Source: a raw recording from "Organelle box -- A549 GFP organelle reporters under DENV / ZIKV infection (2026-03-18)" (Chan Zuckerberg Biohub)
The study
Live A549 human lung adenocarcinoma cells, each well carrying one GFP-tagged organelle marker, were imaged in 3D every 6 h on a spinning-disk confocal. There were two uninfected wells, one dengue-virus well and one Zika-virus well. The collection allows organelles to be compared across these conditions.

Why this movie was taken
It is one of 9 fields with this marker from Zika-virus well D2, and was not chosen for what it shows. Left panel: GFP-tagged TOMM70, marking the mitochondrial outer membrane, as a maximum projection that may not span the cells' whole depth; gamma 0.7, and the brightest parts can saturate. Right panel: the same field in label-free phase reconstructed from brightfield, one plane. Scale 0.353 µm per pixel. Only 4 frames, at 0, 6, 12 and 18 h after the first; filming began a few hours after virus was added (exact delay and dose not given). No channel reports which cells are infected. Cells can move, divide or detach unseen between frames. Bleaching, drift and focus are uncorrected. Fields of one well may overlap and are not independent replicates.

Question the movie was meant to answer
Do the mitochondrial network, cell shape or cell number change over 18 h in a Zika-virus-exposed well, and does any change differ from uninfected wells?

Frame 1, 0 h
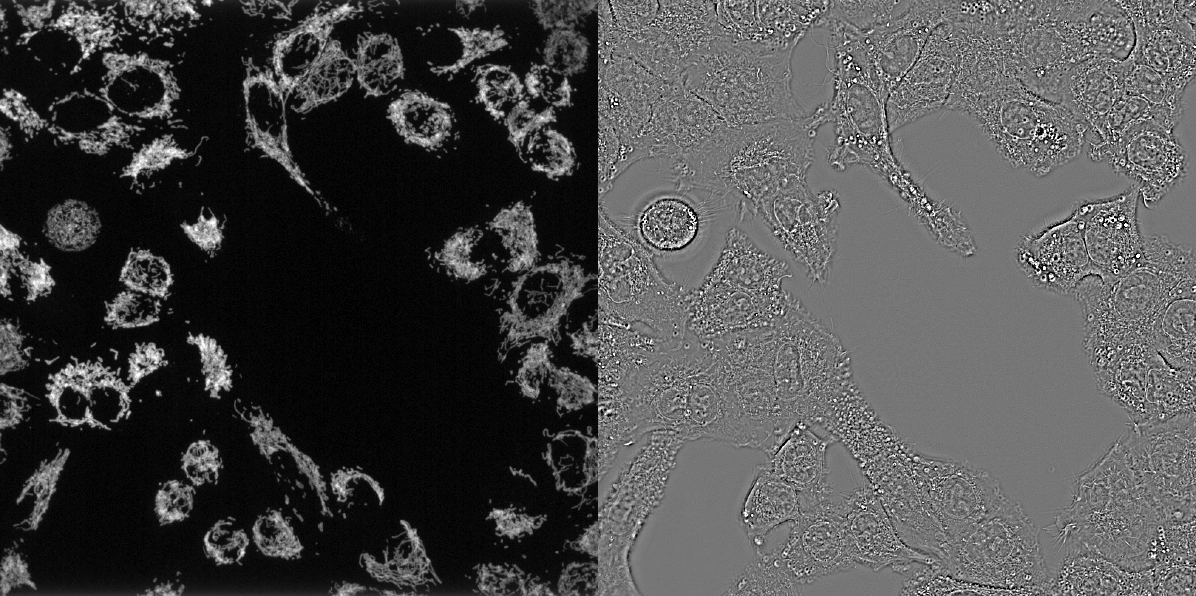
These A549 cells, a lung epithelial cancer line, grow as a flat, motile, dividing sheet. TOMM70 sits in the mitochondrial outer membrane, where it receives proteins for import and, in other work, helps relay antiviral signalling through MAVS. It therefore outlines a network that is constantly remodelled by fusion, fission and transport along microtubules. Zika virus replicates on ER membranes, which contact mitochondria; elongation has been reported in some infected cell types and fragmentation in others. The later frames test whether either appears here, along with cell rounding or loss.

At this first time point most cells look well spread and attached, forming islands around open, cell-free ground. Their mitochondria cluster around dark, oval nuclei and leave much of the thin outer cytoplasm sparsely filled. Network form already varies: some cells hold long, looping filaments, others short rods, and elongated cells align their mitochondria along the cell axis, probably following microtubules. One cell has rounded up, trailing fine retraction fibres, with mitochondria dispersed throughout its body. This fits mitosis better than death, although chromosomes are unlabelled. Nothing identifies infected cells, and virus was added hours earlier, so this is a mixed starting state rather than a pre-infection baseline.

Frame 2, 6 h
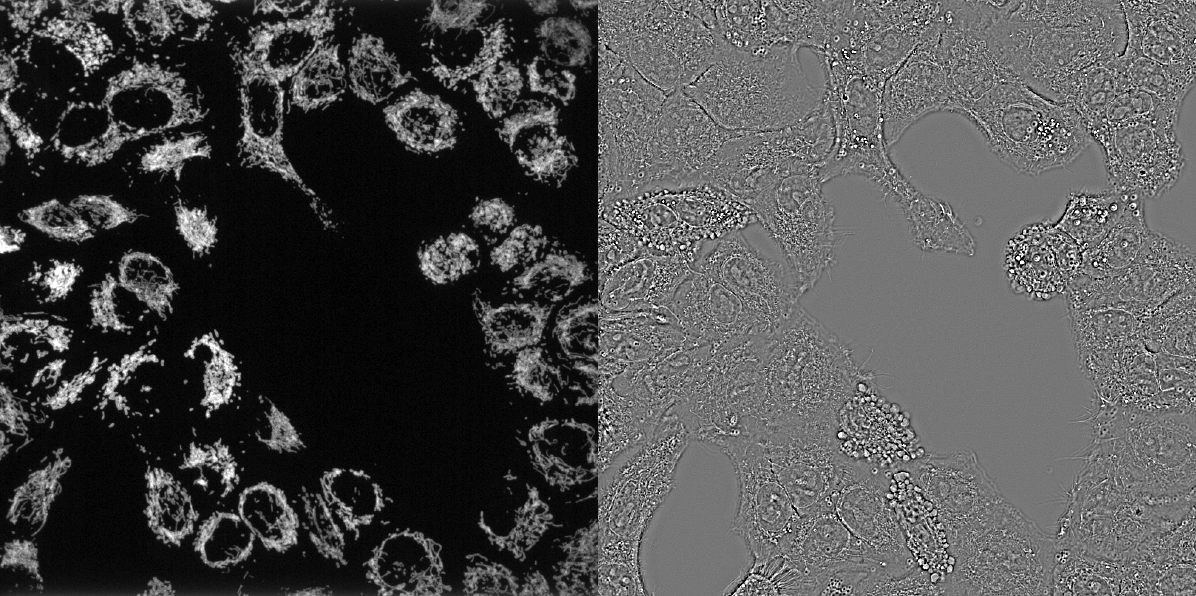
The cells are dividing and spreading. The rounded cell has probably completed division: two adjoining, tapered cells with elongated mitochondria now occupy its place, as expected if a mitotic cell split its mitochondria between daughters that then re-spread. Cytokinesis itself fell between frames. The sheet has also spread, closing small gaps, and cell-free ground has fallen from about 25% to 20% of the field.

At the tip of the opposite island, one of two spread cells has contracted into a rounded, bead-covered body about 20 µm across, crossed by an internal boundary. Its neighbour's mitochondria now form two separate groups. Both cells may therefore have divided or be dividing, although transient contraction could look similar. Along the open edge, where an elongated network and a milder beaded texture lay at 0 h, two cells are covered in round blebs. These may be daughters of one elongated cell or two cells that contracted. Both keep discrete, elongated mitochondria, which argues against advanced death, though stress and early virus damage are not excluded. Uninfected wells in this study also contain bleb-covered living cells, including a new two-cell pair, so blebbing alone does not indicate Zika.

Mitochondria look shorter and thicker in some cells between the two gaps, but short rods existed there before and neighbours keep filaments. No field-wide fragmentation or elongation is evident, and without an infection marker none of this can be assigned to the virus.

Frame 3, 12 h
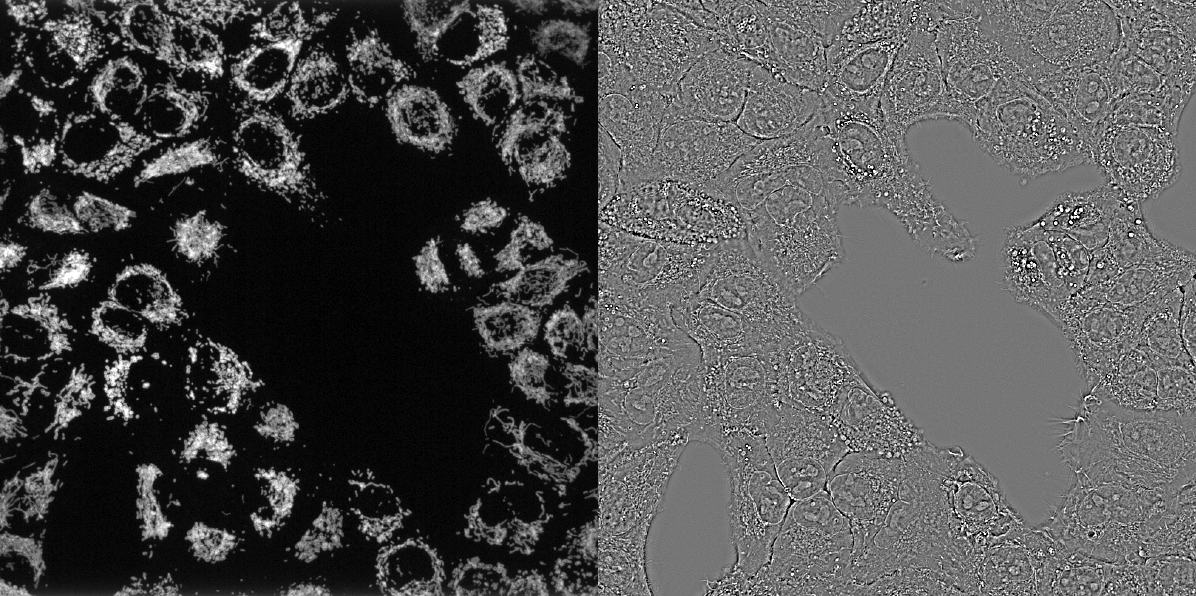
The contracted cells at the tip of the opposite island have flattened again, and four cells, separated by boundaries and each with its own mitochondrial group, lie where two lay at 0 h. This makes division of both original cells the likeliest reading, although cytokinesis was not captured. In the confluent sheet behind the cell with the long protrusion, one large cell has been replaced by two adjoining cells whose mitochondria form crescents on opposite outer sides, another probable division. Along the open edge the larger blebs have gone. Two flatter cells with similarly faint TOMM70 occupy those places, one still beaded at its margin, so re-spreading is more likely than detachment and replacement. The early-death reading at 6 h is therefore weakened.

Mitochondrial remodelling remains uneven. In the cell with the long protrusion, the nucleus and its surrounding mitochondria have moved about 13 µm toward the protrusion, whose tip has hardly moved. Much of the apparent gathering of mitochondria near the nucleus thus comes from the cell body advancing. The network itself has broken mostly into short pieces; they are sparser along the outer protrusion but still reach nearly as far, so fission probably contributed more than withdrawal. Another edge cell has gone from packed to scattered, short mitochondria, while neighbours keep filaments. Patchy fragmentation like this could reflect infection, stress or normal variation.

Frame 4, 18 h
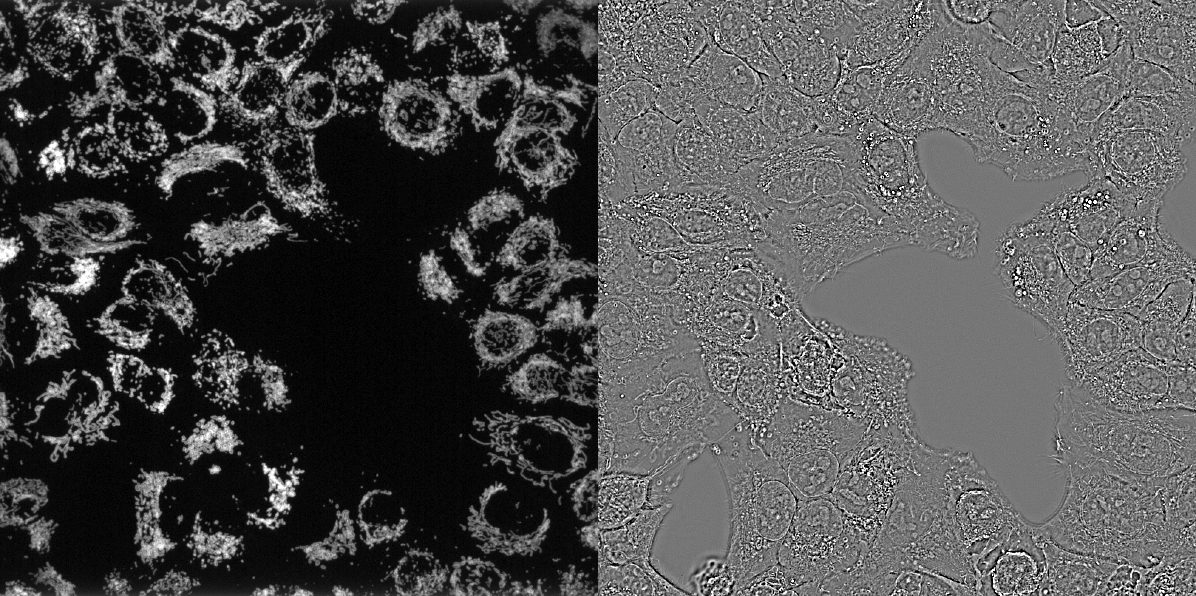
The sheet is still alive and spreading at 18 h. Cells bordering the central gap have pushed broad, thin cytoplasm into it, and cell-free ground has fallen from about 17% to 12.5% of the field. One cell near that edge has redistributed its compact, radial mitochondria into a wide band with long tubules reaching outward, probably along microtubules as it spread. In the cell with the long protrusion, the nucleus has moved about 10 µm further and short mitochondria again populate the broadened extension, so its earlier sparseness was not a lasting loss. Beside the pair of crescent-bearing cells, two small nuclear outlines ringed by short mitochondria now lie where one large one did; division is likely, although migration could look the same.

Remodelling still runs in both directions. The daughters of the cell that was round at 0 h now hold fine, long filaments, while a vesicle-rich, irregular cell behind the advancing edge still contains scattered, punctate mitochondria. Rounded bodies have newly appeared at three places: a coarsely granular one over the smaller gap, one cut by the field border, and one beside the central gap's narrow end. The last replaced a flat cell and holds short mitochondria throughout, which fits entry into mitosis; for all three, stress and early death remain possible.

Over 18 h this field shows no wholesale fragmentation, elongation or cell loss. That does not exclude infection or a slower effect, because infected cells are unmarked.

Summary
TOMM70 on the outer mitochondrial membrane outlines a network shaped by fusion, fission and microtubule-based transport. Here that network changes together with cell shape, division and spreading. At 0 h most cells were spread, with mixed filaments and short rods around their nuclei. One rounded cell held dispersed mitochondria, and by 6 h two adjoining cells with elongated mitochondria occupied its place, so it had probably divided.

Also at 6 h, one cell at the tip of the opposite island had rounded up and two edge cells were covered in blebs, yet kept discrete mitochondria. By 12 h four flat cells lay where two had been at the tip, and flatter cells occupied the blebbed ground, which fits division and re-spreading better than death. Another large cell had become a pair. The cell with a long protrusion had advanced its nucleus into it while its mitochondria broke into short pieces.

By 18 h spreading cytoplasm had narrowed the central gap. Long filaments and scattered puncta coexisted in different cells, and rounded bodies had newly appeared at three places.

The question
Mitochondria and cell shape do change, but locally and in both directions, without field-wide fragmentation or elongation. Cell number probably rises: likely divisions occur in every interval, and cell-free ground falls from about 25% to 12.5%. Cells were not fully counted, and entry, exit or loss between frames could be missed.

Comparison with four fields from two uninfected wells shows no clear difference. They also spread (cell-free ground falls from 40–49% to 19–31%) and contain rounded and bleb-covered cells. The share of mitochondrial area in short pieces rises from 12% to 14% here and from 13% to 16% in another Zika field. It starts at 10–14% and ends at 12–14% in uninfected fields. The Zika fields began denser and the values depend on the detection threshold, so a small effect cannot be judged. The other Zika field also holds a granular, apparently dead cell with faint, diffuse TOMM70, unlike the blebbed cells here. In other work, A549 cells given Zika at one infectious unit per cell began rounding at about 24 h and had detached by about 60 h (PMC9431523). Filming may therefore end before most damage. Infected cells are unmarked.

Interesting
1. *Reversible blebbing.* The first probable daughters were beaded at 6 and 12 h and smoother by 18 h; the edge cells lost their large blebs by 12 h. In an uninfected well, one cell became a beaded pair that later flattened, so virus is not needed. Post-division re-spreading is the leading explanation; stress is possible. Imaging every 10 minutes with membrane and chromatin labels would test this.

2. *A nucleus that follows its protrusion.* The protrusion tip hardly moved, while the nucleus advanced about 13 µm between 6 and 12 h and about 10 µm more by 18 h. Mitochondria shortened, thinned out along the extension, then populated it again. I am fairly confident of this movement; the link between advance and fission is a guess. Imaging nuclei, microtubules and mitochondria together would test it.

3. *Neighbours with opposite networks.* The first probable daughters both held filaments at 18 h, while another probable pair held short pieces. Shared lineage, cell-cycle stage, stress or infection could explain this. Confidence in any cause is low. Lineage tracking with cell-cycle and infection reporters, compared with uninfected wells, would test it.

